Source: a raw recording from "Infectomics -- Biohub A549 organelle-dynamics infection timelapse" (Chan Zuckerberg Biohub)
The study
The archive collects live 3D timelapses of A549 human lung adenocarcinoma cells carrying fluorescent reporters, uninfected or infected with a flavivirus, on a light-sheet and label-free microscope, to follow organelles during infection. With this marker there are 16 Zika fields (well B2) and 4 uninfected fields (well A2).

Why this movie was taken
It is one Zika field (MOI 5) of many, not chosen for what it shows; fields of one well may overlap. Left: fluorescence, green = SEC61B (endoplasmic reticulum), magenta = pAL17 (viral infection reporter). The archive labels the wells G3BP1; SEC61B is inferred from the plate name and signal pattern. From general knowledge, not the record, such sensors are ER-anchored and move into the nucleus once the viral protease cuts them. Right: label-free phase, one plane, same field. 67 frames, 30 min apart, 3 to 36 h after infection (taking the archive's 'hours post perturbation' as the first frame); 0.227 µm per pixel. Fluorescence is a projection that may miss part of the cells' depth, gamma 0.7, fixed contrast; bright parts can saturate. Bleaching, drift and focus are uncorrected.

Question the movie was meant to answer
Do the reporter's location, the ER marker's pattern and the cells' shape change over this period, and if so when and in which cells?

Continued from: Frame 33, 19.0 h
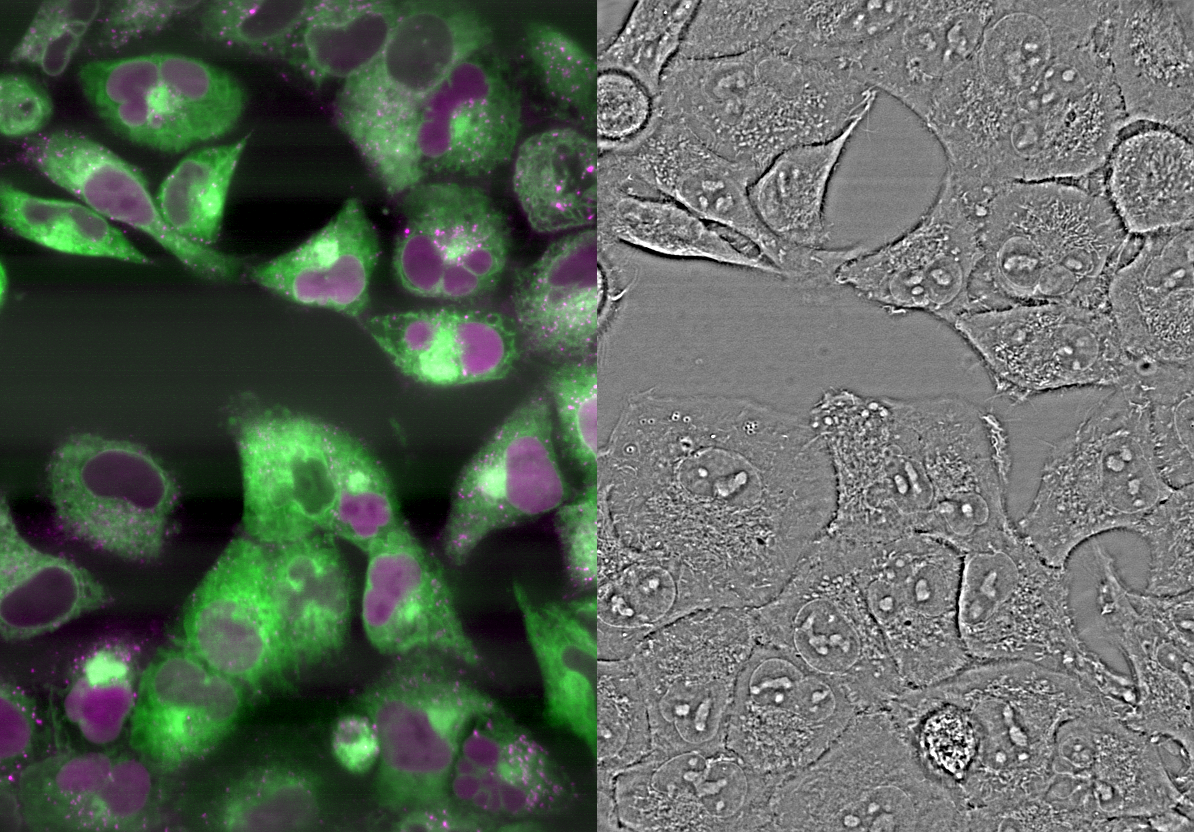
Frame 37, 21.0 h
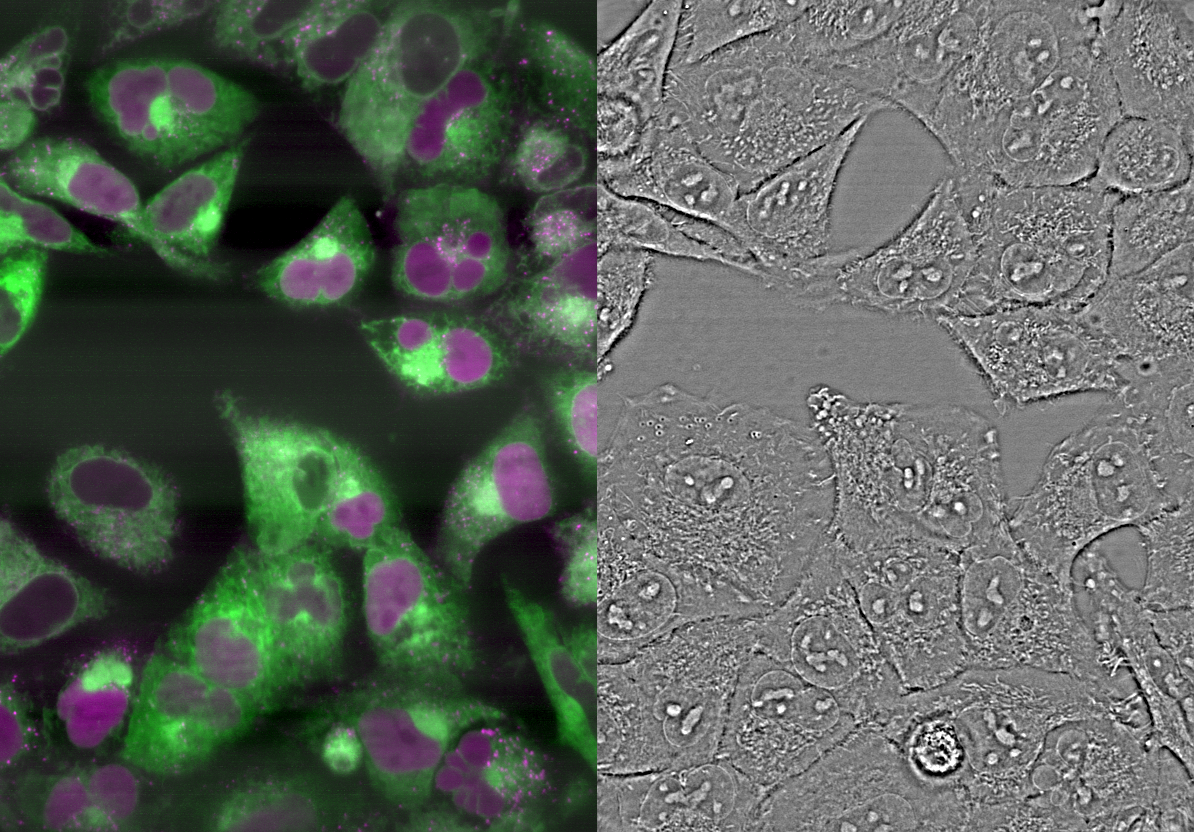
Infected cells keep consolidating their ER, with no abrupt change. In the triangular cell the juxtanuclear SEC61B patch persists above a bilobed nucleus whose far-side notch, present since the patch formed, remains, so pressure from the ER mass alone does not explain its shape. The cell below it retains a dense ER mass, with only coarse strands and gaps toward its edge, as if peripheral membrane were being drawn inward. Patches also sharpen in the SEC61B-rich daughters left of the small gap, with modest nuclear pAL17, possibly a later stage of infection. The trinucleate-looking cell joins them: its nuclei go from no brighter than their surroundings at 19 h to nearly twice as bright by 21 h. The large left cell keeps spread ER and a dim nucleus.

Division continues. The rounded right-border cell becomes two bodies by 20 h, and both daughters show nuclei by 20.5 h, confirming mitosis. A blebbing cell enters at the left border at 19.5 h and flattens by 21 h, perhaps a new daughter. The compact lower body shrinks and stays refractile, which does not settle whether it is dying or only poorly attached.

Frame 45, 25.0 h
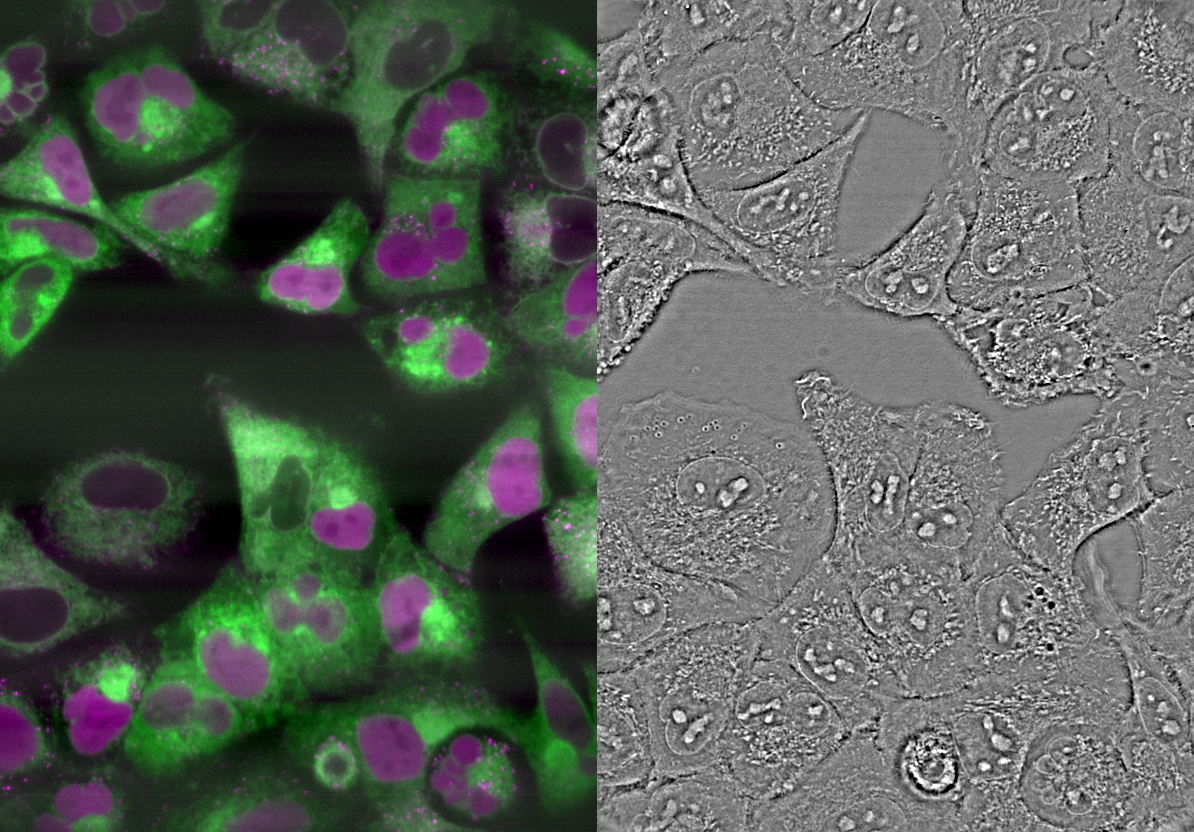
Infection now moves from ER gathering toward ER disruption in at least one cell. In the cell below the triangular one, the dense SEC61B mass breaks up at its edge into bright round bodies by 23.5 h, then into strands around dark spaces by 24.5-25 h, while phase shows a rougher, vacuole-like cytoplasm. This probably reflects swollen or rearranged membranes; in other work, Zika infection causes ER-derived vacuolation (PMC6971992). A cell on the right flank of the central island gains a cluster of dark round granules from about 23 h, beside its strengthening ER patch; these could be vacuoles or lipid droplets.

Nuclear pAL17 rises further in the triangular cell and in several central-island cells, to about two to three times the surrounding cytoplasm, consistent with continuing protease activity. The triangular cell's compact patch loosens by 25 h. A patch left of the small gap also fades from 22.5 h, so compact patches are not a fixed end state. The large left cell and the SEC61B-rich cell at the island's tip keep spread ER and dim nuclei.

The left-border cell that rounded at 15.5 h never visibly divides. Its SEC61B fades from view by about 24 h while its outline persists, so it has probably lifted off or died. The compact lower body shows a SEC61B shell around a dark centre, which could be a nucleus as easily as an empty shell.

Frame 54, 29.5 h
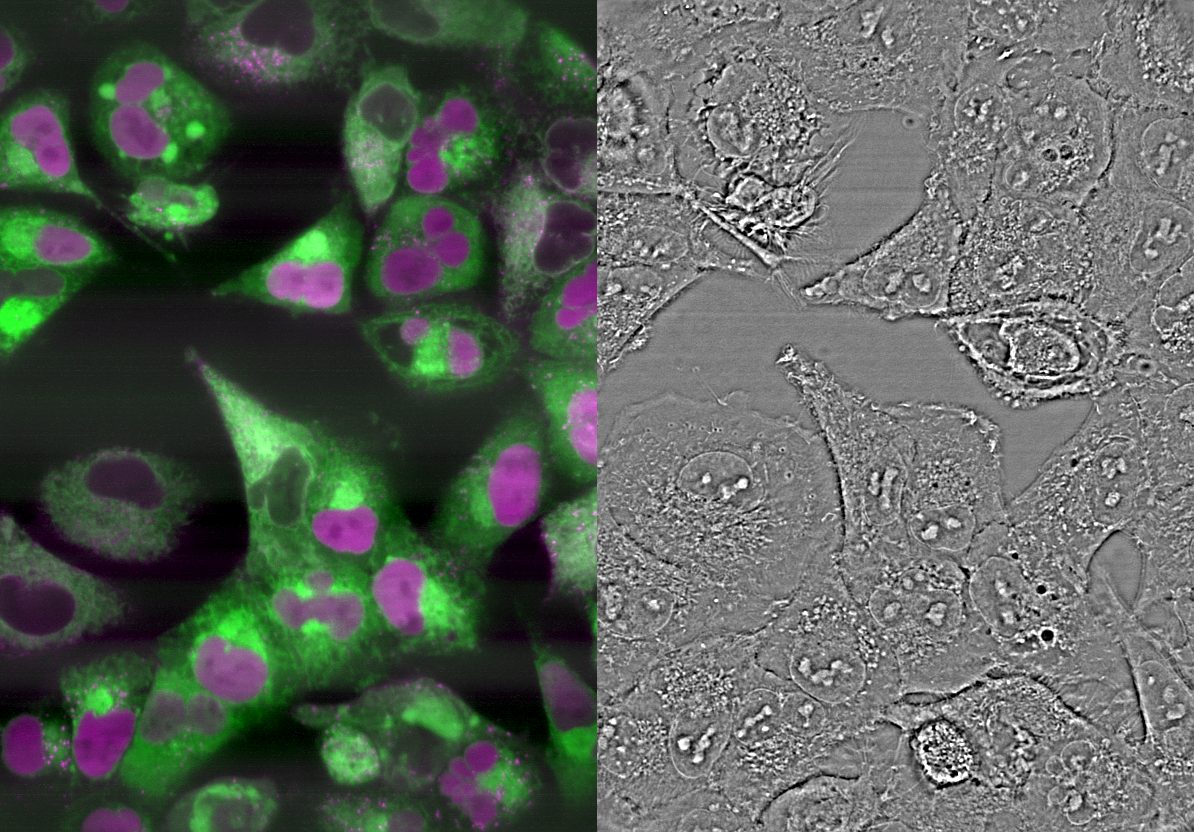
A first reporter-positive cell now dies, while others go deeper into ER disruption. The cell left of the small gap is still spread at 28.5 h, but by 29 h it is a shrunken, blebbing body held by retraction fibres. Its nuclear pAL17 largely fades by 29.5 h, favouring apoptosis-like death over mitosis.

The lobed upper cell follows a slower course: large vacuoles appear by 26.5-27 h, then its SEC61B patch breaks into dense globules by 28 h. In the lobed-nucleus cell above the trinucleate-looking one, SEC61B opens around one or two dark vacuoles inside its patch from 28-28.5 h. The cell below the triangular one keeps a central ER mass, but a large clear space opens around it, crossed by SEC61B strands, resembling paraptosis-like vacuolation. The triangular cell's patch re-condenses, so its loosening at 25 h was not the start of breakdown.

Division continues beside this. A dim-nucleus upper cell loses its nuclear outline at 27 h, rounds by 27.5 h, is two bodies at 28 h, and one daughter has spread by 29 h. A reporter-positive cell on the lower island loses its nuclear pAL17 and nucleoli between 28.5 and 29 h while still flat, then pulls in its margins by 29.5 h. Envelope breakdown at mitotic entry would explain this, though death is not excluded. The large left cell and the island-tip cell still lack strong nuclear reporter.

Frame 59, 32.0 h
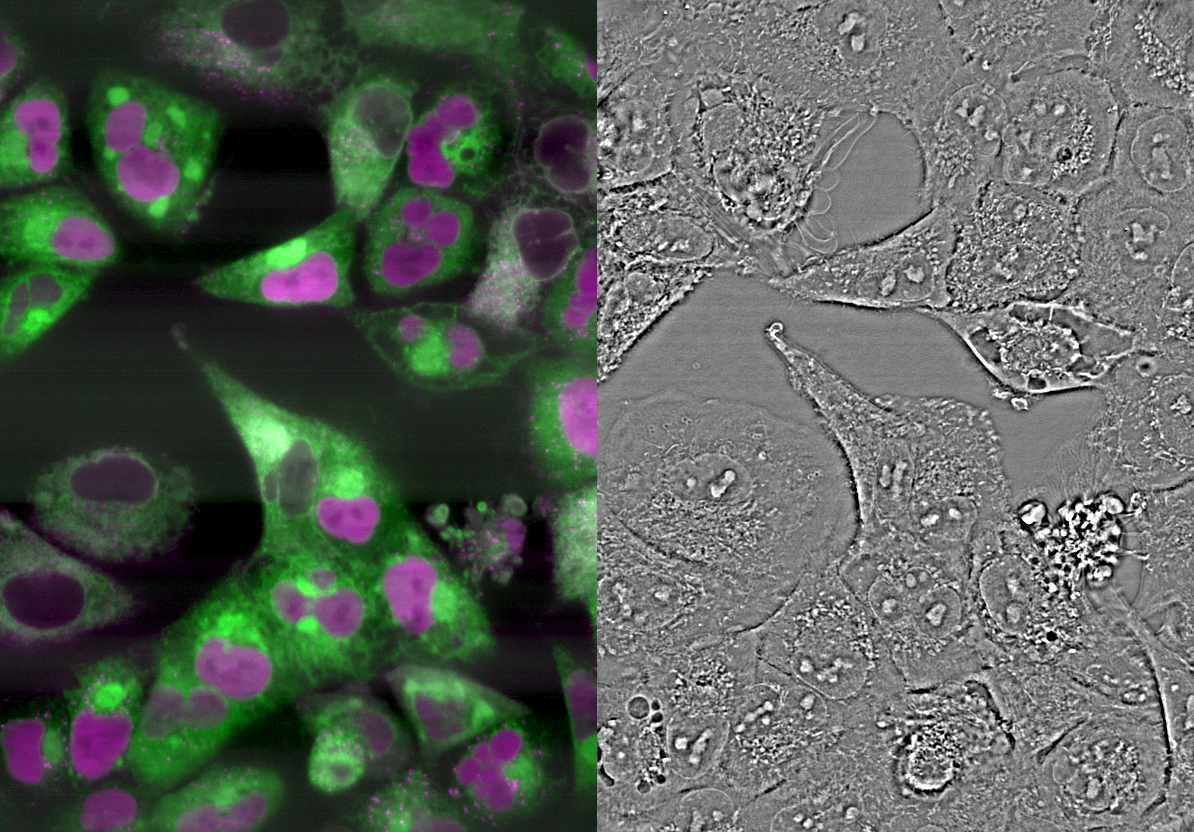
A second reporter-positive cell dies, this time abruptly. The strongly positive cell across the gap from the island's right flank, beside the lower gap, is still spread with an intact nucleus at 31 h. By 31.5 h it is a cluster of refractile bodies, with SEC61B-lined vesicles and pAL17 shrunk to a small fragment. This is probably apoptosis, in which caspase-driven contraction and blebbing break the cell apart; its ER showed no large vacuoles beforehand.

The lower-island cell that lost its nuclear reporter was entering mitosis. It is round with a plate-like bar at 30.5 h, and two daughters with modest nuclear pAL17 spread by 32 h, so a reporter-positive cell can still divide.

The earlier dying cell shrinks to debris against the lobed cell by 31 h and is barely visible by 32 h, perhaps engulfed or detached. The cell below the triangular one survives with its large clear spaces, flattening into an angular shape. A lower-left reporter-positive cell gains a chain of vacuoles around its nucleus from 31 h, so vacuolation reaches another cell.

Infection also seems to reach a late cell. The island-tip cell, dim until now, packs SEC61B into a patch above its nucleus by 31.5-32 h, and its nuclear pAL17 begins to climb. The large left cell keeps a dim nucleus.

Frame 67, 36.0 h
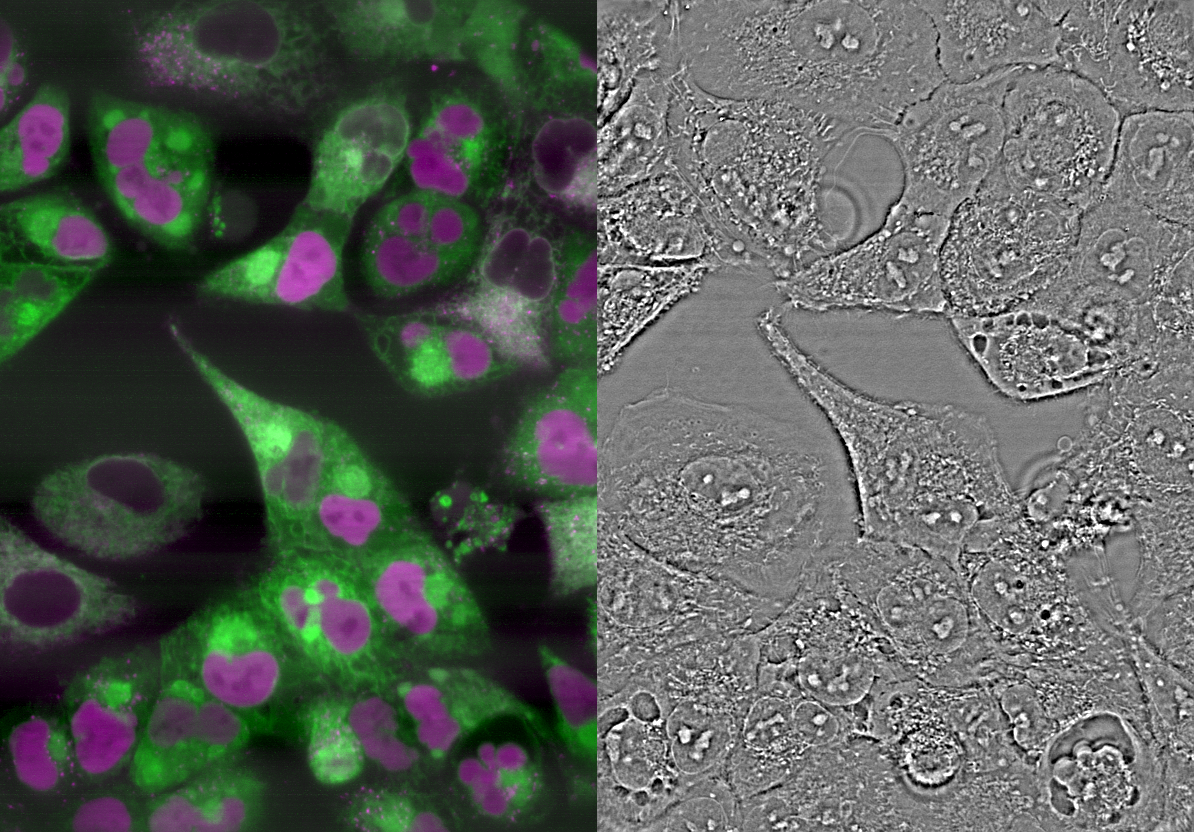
Infection now persists more than it kills: most reporter-positive cells stay attached, and no new cell is clearly seen to fragment. The two lower-island daughters regain strong nuclear pAL17 by about 33.5 h. This fits re-import through resealed envelopes, perhaps with continuing cleavage. The island-tip cell becomes a late convert: its patch stays and its nuclear pAL17 climbs past the surrounding cytoplasm, roughly doubling since 30 h.

Vacuolation spreads but can also recede. The lower-right cell with lobed nuclei gains peripheral vacuoles from 32.5 h, which enlarge into a clear crescent largely surrounding its nuclei and remaining ER by 35.5-36 h, yet nuclear pAL17 is retained. In the lobed-nucleus cell above the trinucleate-looking one, the holes shrink by about 33.5 h. The cell below the triangular one holds very large, septate clear spaces until 35-35.5 h, then shows only smaller peripheral vacuoles and more evenly spread SEC61B at 36 h. A single frame cannot show whether that recovery lasts. Its nuclear pAL17 dims at 32.5-33.5 h and returns at 34 h, most likely because the contracted cell lifted its nuclei out of the imaged depth. The triangular cell's nucleus turns and loses its notch as its patch softens.

The fragmented cell keeps SEC61B-lined vesicles but loses pAL17. The compact lower body elongates around a nucleus-like centre at 34.5-35.5 h, then re-rounds, so it is probably alive. The large left cell still lacks strong nuclear reporter.

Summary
Zika makes and cuts its polyprotein at the ER, so viral takeover reshapes this membrane; in other work infection gathers Sec61β-rich ER into a dense perinuclear zone holding viral RNA (PMC7708840). The protease probably also frees pAL17 to enter nuclei. From 3 to about 12 h, A549 cells spread, crawl and divide with reticular SEC61B, punctate pAL17 and faint nuclear haze. From about 13-15 h, some cells gather ER into juxtanuclear patches, probably replication compartments. Nuclear pAL17 rises modestly by 16.5 h and convincingly in a subset by 19 h. In reporter-positive nuclei followed to 36 h it goes from roughly 0.5-1 times the surrounding cytoplasm at 13 h to 2.3-5.7 times, whereas nuclei in two uninfected fields stay near 0.6. SEC61B in one cell breaks into globules and strands around dark spaces by 25 h; vacuolation later appears in others. One reporter-positive cell shrinks and blebs at 29 h and another fragments at 31.5 h, probably by apoptosis. Most remain attached at 36 h, and one completes division around 29-32 h. The large left cell keeps spread ER and a dim nucleus throughout; the island-tip cell converts only after 31 h.

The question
Answered for this field: all three features change, but asynchronously. pAL17 moves into nuclei from about 13-16 h in the earliest cells (triangular, the one below it, island flank), by 21 h in the trinucleate-looking cell and after 31 h in the island-tip cell, and keeps climbing to about 31 h in most (compare 8.5, 16.5, 25 and 36 h). ER patches appear at about the same time or slightly before, so their order is not secure. Shape changes that may be specific to infection come latest: vacuolation from about 24 h and fragmentation at 29-31.5 h; earlier rounding was often mitosis. Two uninfected fields show no comparable nuclear filling and no compact ER patches in the frames compared, while a second Zika field shows both. Zika is therefore the likely cause of those two changes, though without viral staining infection of each cell is inferred. Rounding and edge vesicles also occur uninfected.

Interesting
1. pAL17 puncta fade more in infected wells: between 3 and 36 h the summed bright-punctum signal falls 3- to 4-fold in two Zika fields but 1.2- to 2.2-fold in two uninfected ones. Cleavage may drain the uncut pool. The large left dim cell loses its puncta as well, so bleaching or dilution contributes; unsure of the cause. Test with a protease-dead virus or uncleavable reporter, plus a lysosome marker.

2. Sister cells share their fate. Both daughters of the 7.5 h division and both of the 14 h division fill their nuclei with pAL17, and a cell already positive divides at 29-32 h, its daughters regaining strong nuclear pAL17 by 33.5 h. Infection may therefore permit mitosis and pass to both daughters. Confident of the lineages, unsure about inheritance, since at this dose sisters could be infected separately. Test by tracking a chromatin marker, then staining dsRNA and NS3 in the daughters.

3. Vacuolated cells survive for hours. The cell below the triangular one carries large clear spaces from about 26 to 35.5 h without dying, and they are mostly gone at 36 h. In other work such ER-derived vacuolation ends in paraptosis-like death (PMC6971992), so it may be slow or partly reversible here. Sure of the survival, unsure of the recovery, which rests on the last frame. Test with longer full-volume imaging, a luminal ER marker and a caspase reporter.

